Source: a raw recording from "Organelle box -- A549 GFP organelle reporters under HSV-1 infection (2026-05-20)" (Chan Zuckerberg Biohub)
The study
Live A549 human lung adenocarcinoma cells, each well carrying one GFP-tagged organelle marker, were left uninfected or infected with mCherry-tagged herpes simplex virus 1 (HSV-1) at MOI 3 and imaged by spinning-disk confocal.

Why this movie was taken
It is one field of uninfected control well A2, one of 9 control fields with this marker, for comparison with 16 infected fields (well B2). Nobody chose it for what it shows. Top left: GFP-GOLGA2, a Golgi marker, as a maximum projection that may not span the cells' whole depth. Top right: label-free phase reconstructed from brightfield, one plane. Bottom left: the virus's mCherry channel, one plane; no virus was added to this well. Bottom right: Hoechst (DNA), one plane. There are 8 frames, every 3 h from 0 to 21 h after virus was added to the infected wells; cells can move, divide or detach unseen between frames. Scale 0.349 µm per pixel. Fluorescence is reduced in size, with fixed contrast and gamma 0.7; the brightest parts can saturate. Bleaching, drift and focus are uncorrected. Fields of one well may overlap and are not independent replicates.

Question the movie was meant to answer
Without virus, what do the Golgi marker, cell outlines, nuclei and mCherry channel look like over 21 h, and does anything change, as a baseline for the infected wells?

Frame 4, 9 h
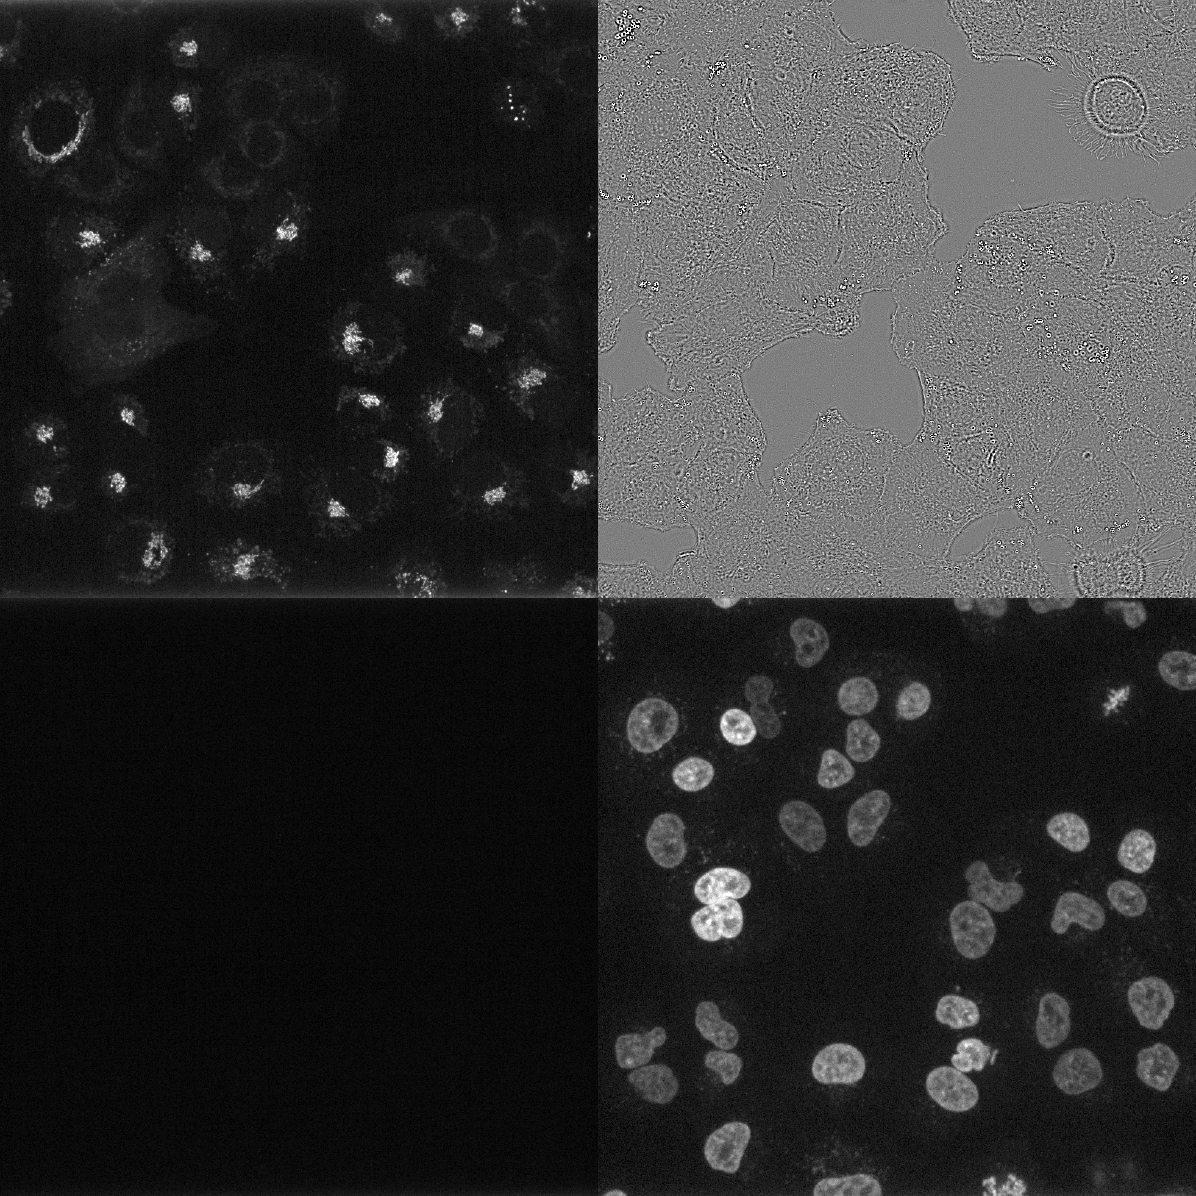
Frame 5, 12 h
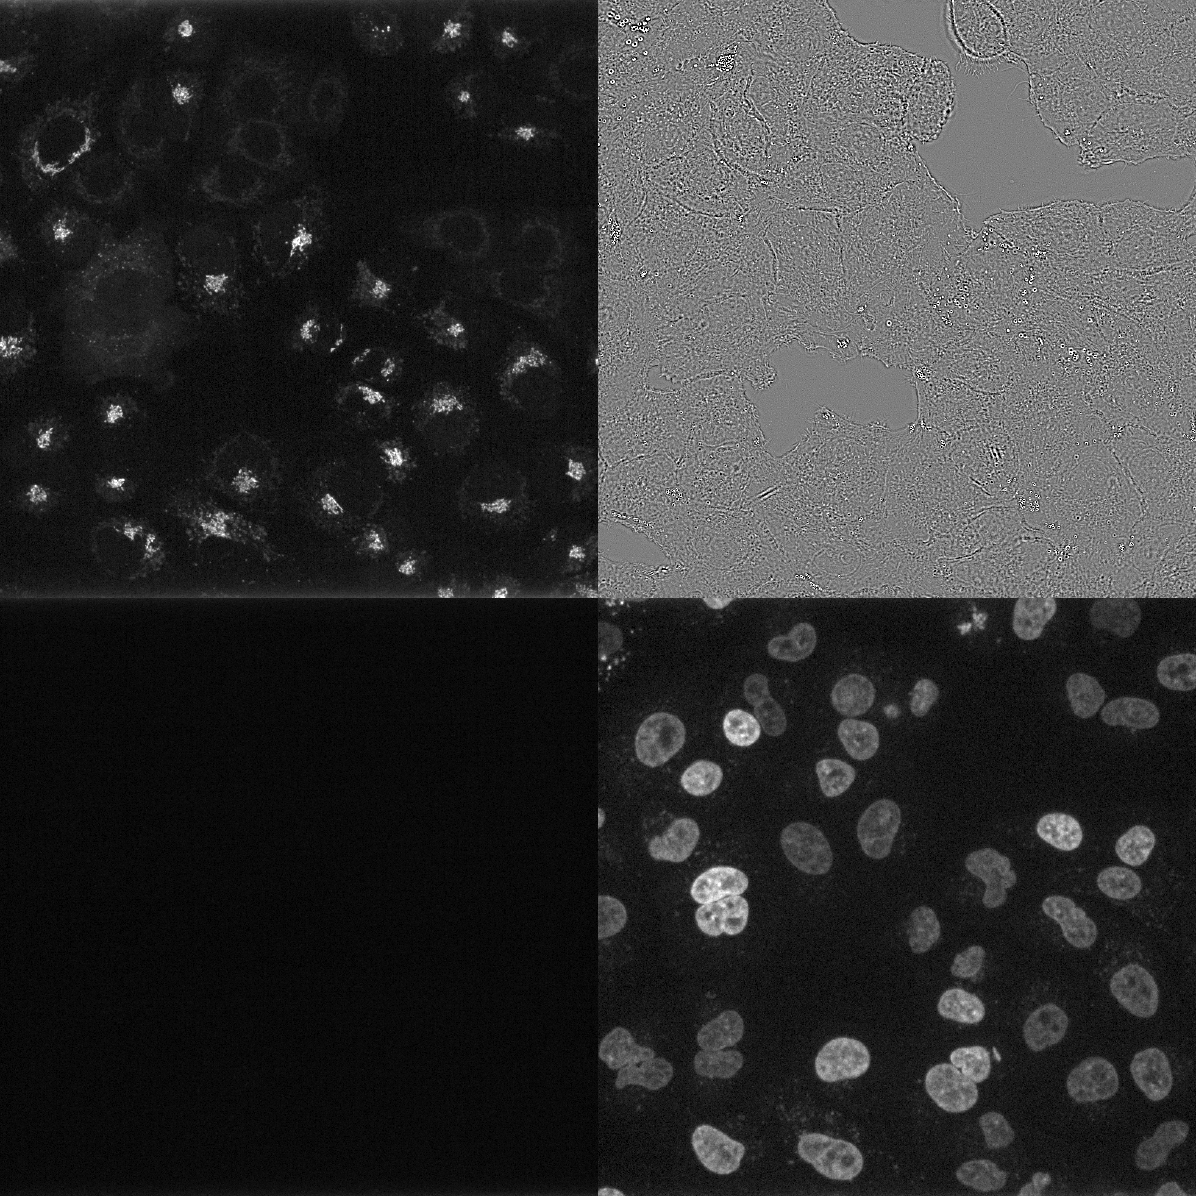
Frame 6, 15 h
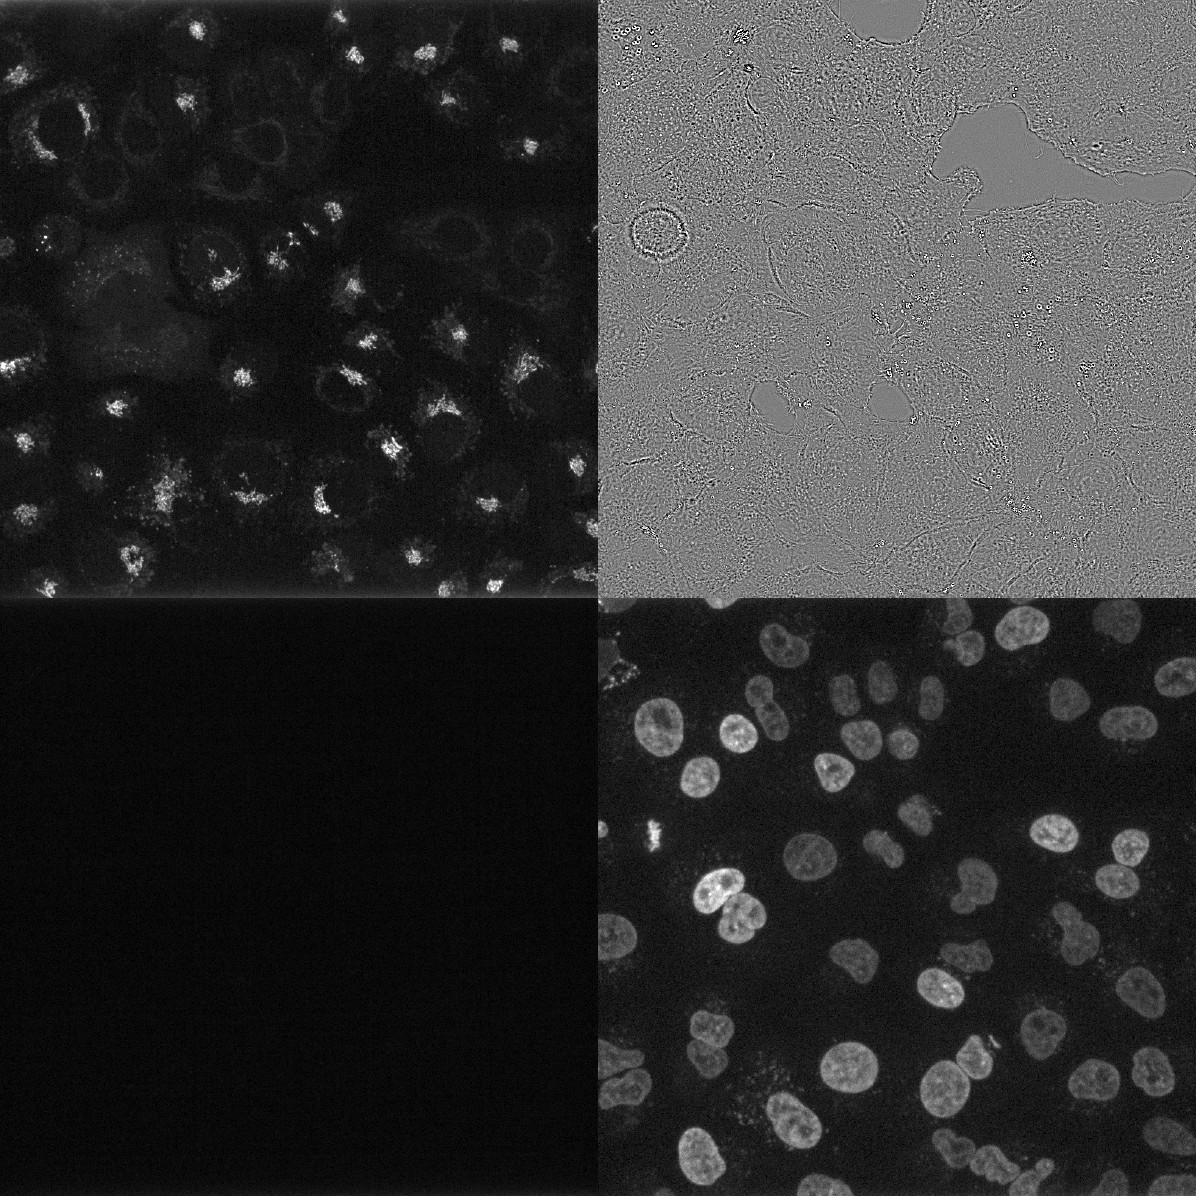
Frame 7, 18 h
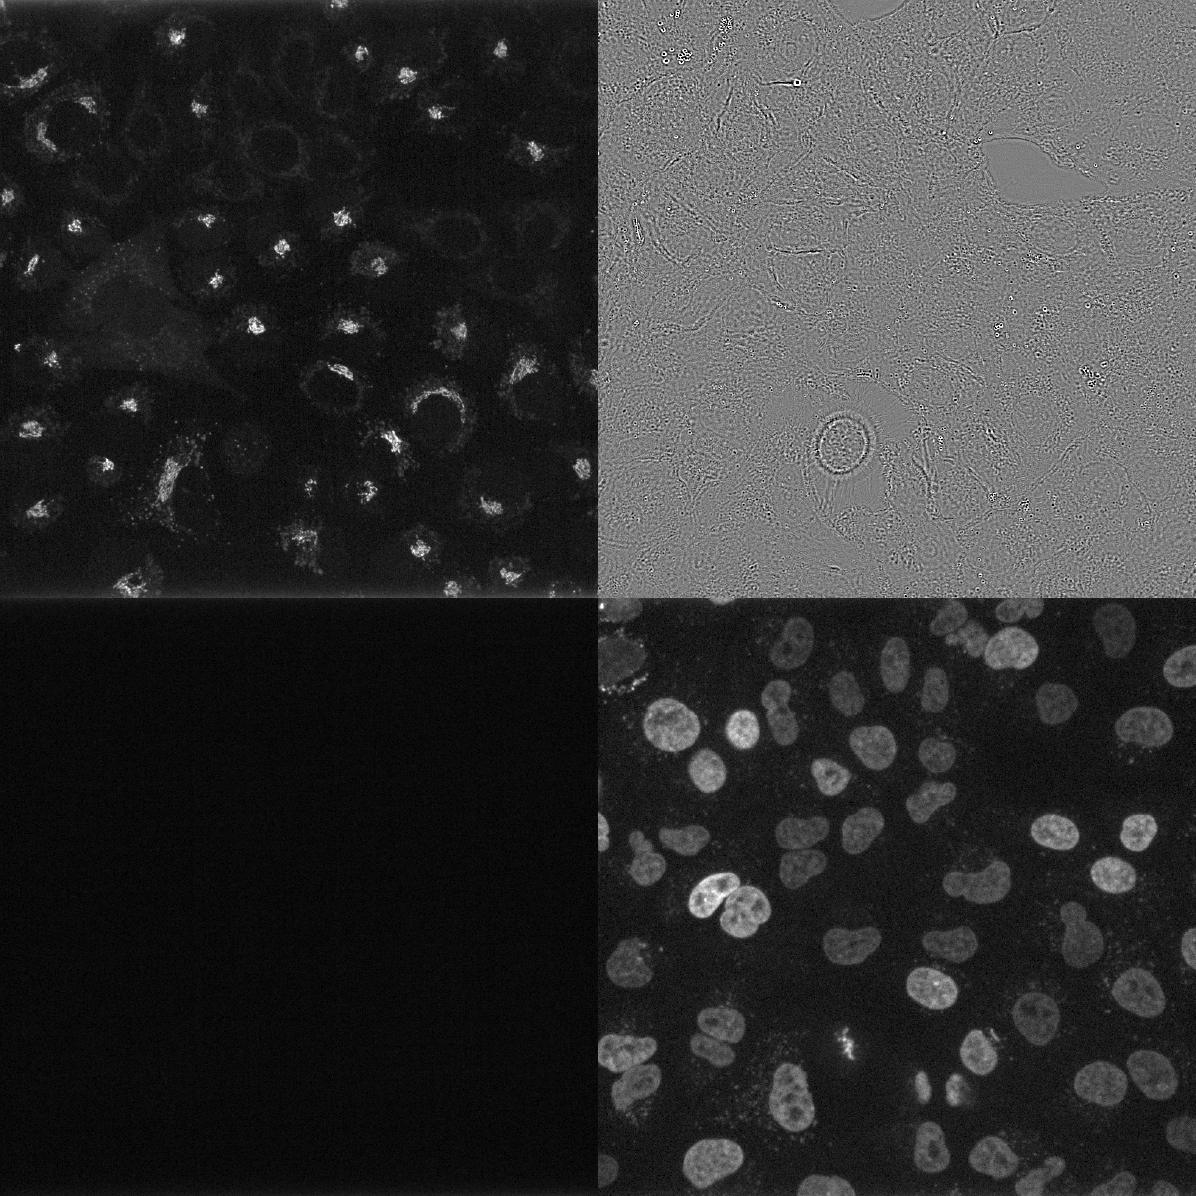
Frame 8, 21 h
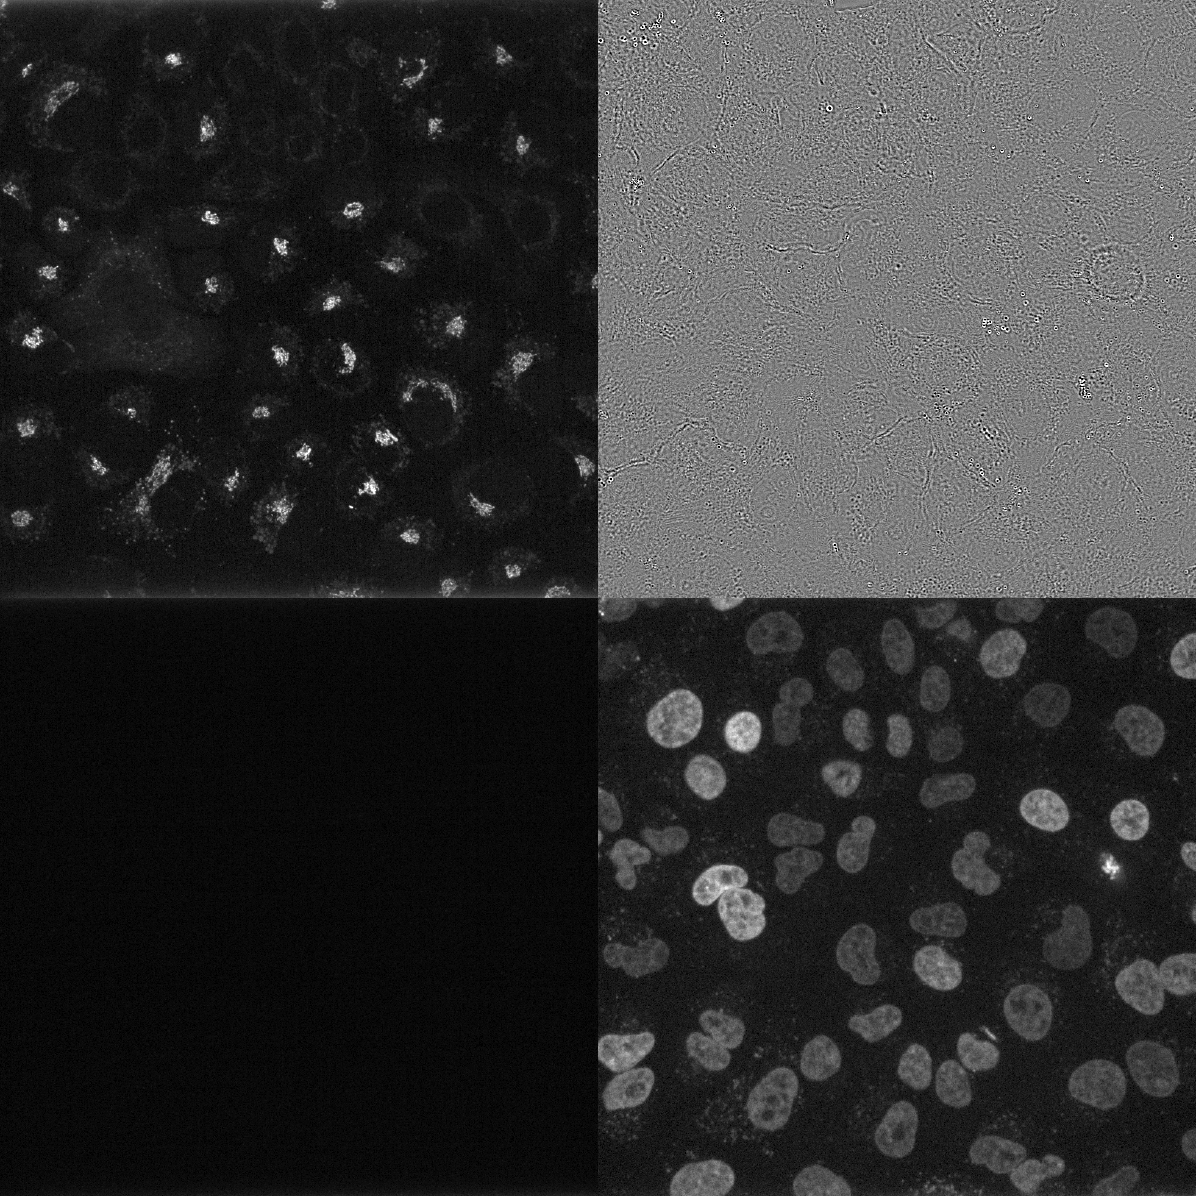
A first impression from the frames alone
Extranuclear grains in the Hoechst channel become noticeable, and one patch overlies the cell with lasting scattered GOLGA2 puncta. In the later frames fine Hoechst-channel grains lie around some nuclei, clearest at 15–18 h, and are hardly visible at 0 h. One dense patch falls in the same region as the undivided cell whose scattered GOLGA2 puncta the notes treat as Golgi variation. The same place in two channels raises the possibility that some puncta are autofluorescent lysosomes or lipofuscin, lysosomal dye or GFP bleed-through rather than Golgi fragments (inference). That would change the baseline claim that undivided control cells can have a lastingly dispersed Golgi. Alternatively, a crowded stressed cell could contain both dispersed Golgi and more lysosomes. DNA-containing grains, including mitochondrial DNA or mycoplasma, also need excluding.

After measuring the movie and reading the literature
Some scattered 'Golgi' dots also glow in DNA-dye channel
In uninfected lung cancer cells, small grains outside the nucleus become more common in the DNA-dye channel over 21 hours, and in one cell with a spread-out Golgi 60 of 257 faint outlying Golgi-marker dots (five frames added together) sat on such grains, about five times more than chance, while the bright central Golgi showed no such excess.

First, what could not be tested: no unstained or GFP-negative cells, no lysosome label, no second Golgi antibody and no mycoplasma test are available. The identity of the grains is inferred.

Are the scattered Golgi-marker dots in one uninfected A549 cell really Golgi? The Hoechst grains over it are real. In the main movie, spots outside nuclei rise from 62 to 337 in 21 h, inverted-contrast spots only from 9 to 30, and counts per nucleus from 2.1 to 6.5; all four control fields rise, though they share one well. Nuclear edges become slightly less sharp, so better focus is not the cause; a changed depth within the cytoplasm remains possible. The named cell already has grains at 9 h.

In that cell the two channels share some objects. Fine detail correlates best at exactly zero shift in five of five frames. Adding frames 4-8, 60 of 257 outlying GFP dots sit on a grain where 11 are expected; 3 of 112 dots in the bright central ribbon do, where 2.7 are expected. At the strictest threshold the excess is absent in the first two frames. Few grains lie within the ribbon, so that comparison is weaker than it looks, and pooled grains over Golgi-bright areas in other cells do show some excess. Even so, the central stretched Golgi looks genuine, and most outlying dots, 197 of 257, have no detected grain.

The overlap is common but not universal: 38 of 65 control cells with enough grains at 21 h exceed chance, 27 do not. It is not plain Hoechst spill-over, because 730 nuclei show almost no dependence of GFP on Hoechst, nor plain GFP spill-over, because the ribbon is not matched. Around one flat binucleate cell without a Golgi ribbon, 20 of 31 grain sightings coincide, but that cell has diffuse GFP.

Lysosomes or storage bodies glowing broadly, perhaps with trapped Hoechst, fit best. Against this, most grains lack GFP, the per-grain brightness correlation is weak, GFP per grain falls as grains increase, and phase texture is not usefully enriched at grains. Golgi-derived vesicles touching or entering lysosomes remain possible.

Maximum projection can superimpose unrelated depths, which the shifted null covers, and it can hide true matches.

The nearest opened paper shows Hoechst turning green after UV or strong acid. What remains is a practical caution: check for Hoechst-positive dots before scoring dispersal. The archive's LAMP1 wells plus a GFP-negative, unstained well would settle identity.

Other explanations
1. Dispersed Golgi plus separate lysosomes in one area: probably true for most outlying dots (197/257 unmatched), but not the zero-shift excess. As the whole account, 0.15.
2. Plain Hoechst spill-over into GFP: against, slope 0.010 in 730 nuclei; 62 nuclei above 500 Hoechst units have median GFP 34, versus 32 below 200. 0.03. A green-shifted acid or light-converted Hoechst confined to grains is not excluded, and is part of the best account.
3. GFP spill-over into Hoechst: against, the brightest GFP puncta show 3/112 matches, expected 2.7. 0.03.
4. GOLGA2-GFP delivered to lysosomes, or real Golgi/endosome vesicles docked on lysosomes within 0.5 um: not tested; overlap around a cell without a ribbon argues against it as sole cause. 0.15.
5. Mycoplasma or mitochondrial DNA: not tested; no clear reason for GFP overlap. 0.04.
6. Focal plane change making grains more visible: edge sharpness does not improve, but plane depth is unknown. May contribute to the rise; cannot create registered overlap. 
7. Noise or display scaling: inverted-spot control and fixed contrast exclude it as the main cause.

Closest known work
Nearest opened: PMC4246133 (passages): Hoechst 33258 becomes blue-excited and green-emitting after UV or at very low pH (seen at pH 3.0, not 6). Same: one dye entering a green channel. Differs: fixed fibroblasts, pH below usual lysosomes, no cytoplasmic grains studied. What is left as new is only the measured size of this confound for GOLGA2 dots in live A549.
PMC6392149 (not opened, abstract): converted Hoechst mimics GFP recruitment at laser-damaged DNA.
PMC11468280 and PMC10906819 (opened by word search): live imaging with Hoechst 33342; passages returned report no such grains.
PMC7674423 (not opened, abstract): Hoechst emission depends on protonation; bacterial transporter.
PMC5085087 (passages): A549 form multilamellar bodies over days of culture; no such Hoechst result.
PMC5412314 (not opened, abstract): lipofuscin-like autofluorescence and autophagy in retinal cells.

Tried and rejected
Misregistration: no displaced cross-correlation peak; the nuclear-edge registration test was inconclusive at 0 h and gave 2 px or less at 9 and 18 h. Chance overlap from local crowding: rejected with a null kept inside the outlying compartment. Rise from cell number alone: rejected, counts per nucleus rise. Phase match: tested, no useful enrichment. Three apparent bright-GFP 'nuclei' at 21 h are mask fragments of 1-7 px under a Golgi, not nuclei. My earlier statement that brighter grains carry proportionally more GFP holds only for bin averages. GFP is a maximum projection: dots from other depths can fall on grains by chance (covered by the shifted null) and true overlap may be missed; implanted spots of amplitude 20 and 40 were recovered at only 8% and 59%. Reduced size and saturation limit resolution to about 0.5 um. A check failed for memory and was redone; the infinite mean-Hoechst null in a check is not used.

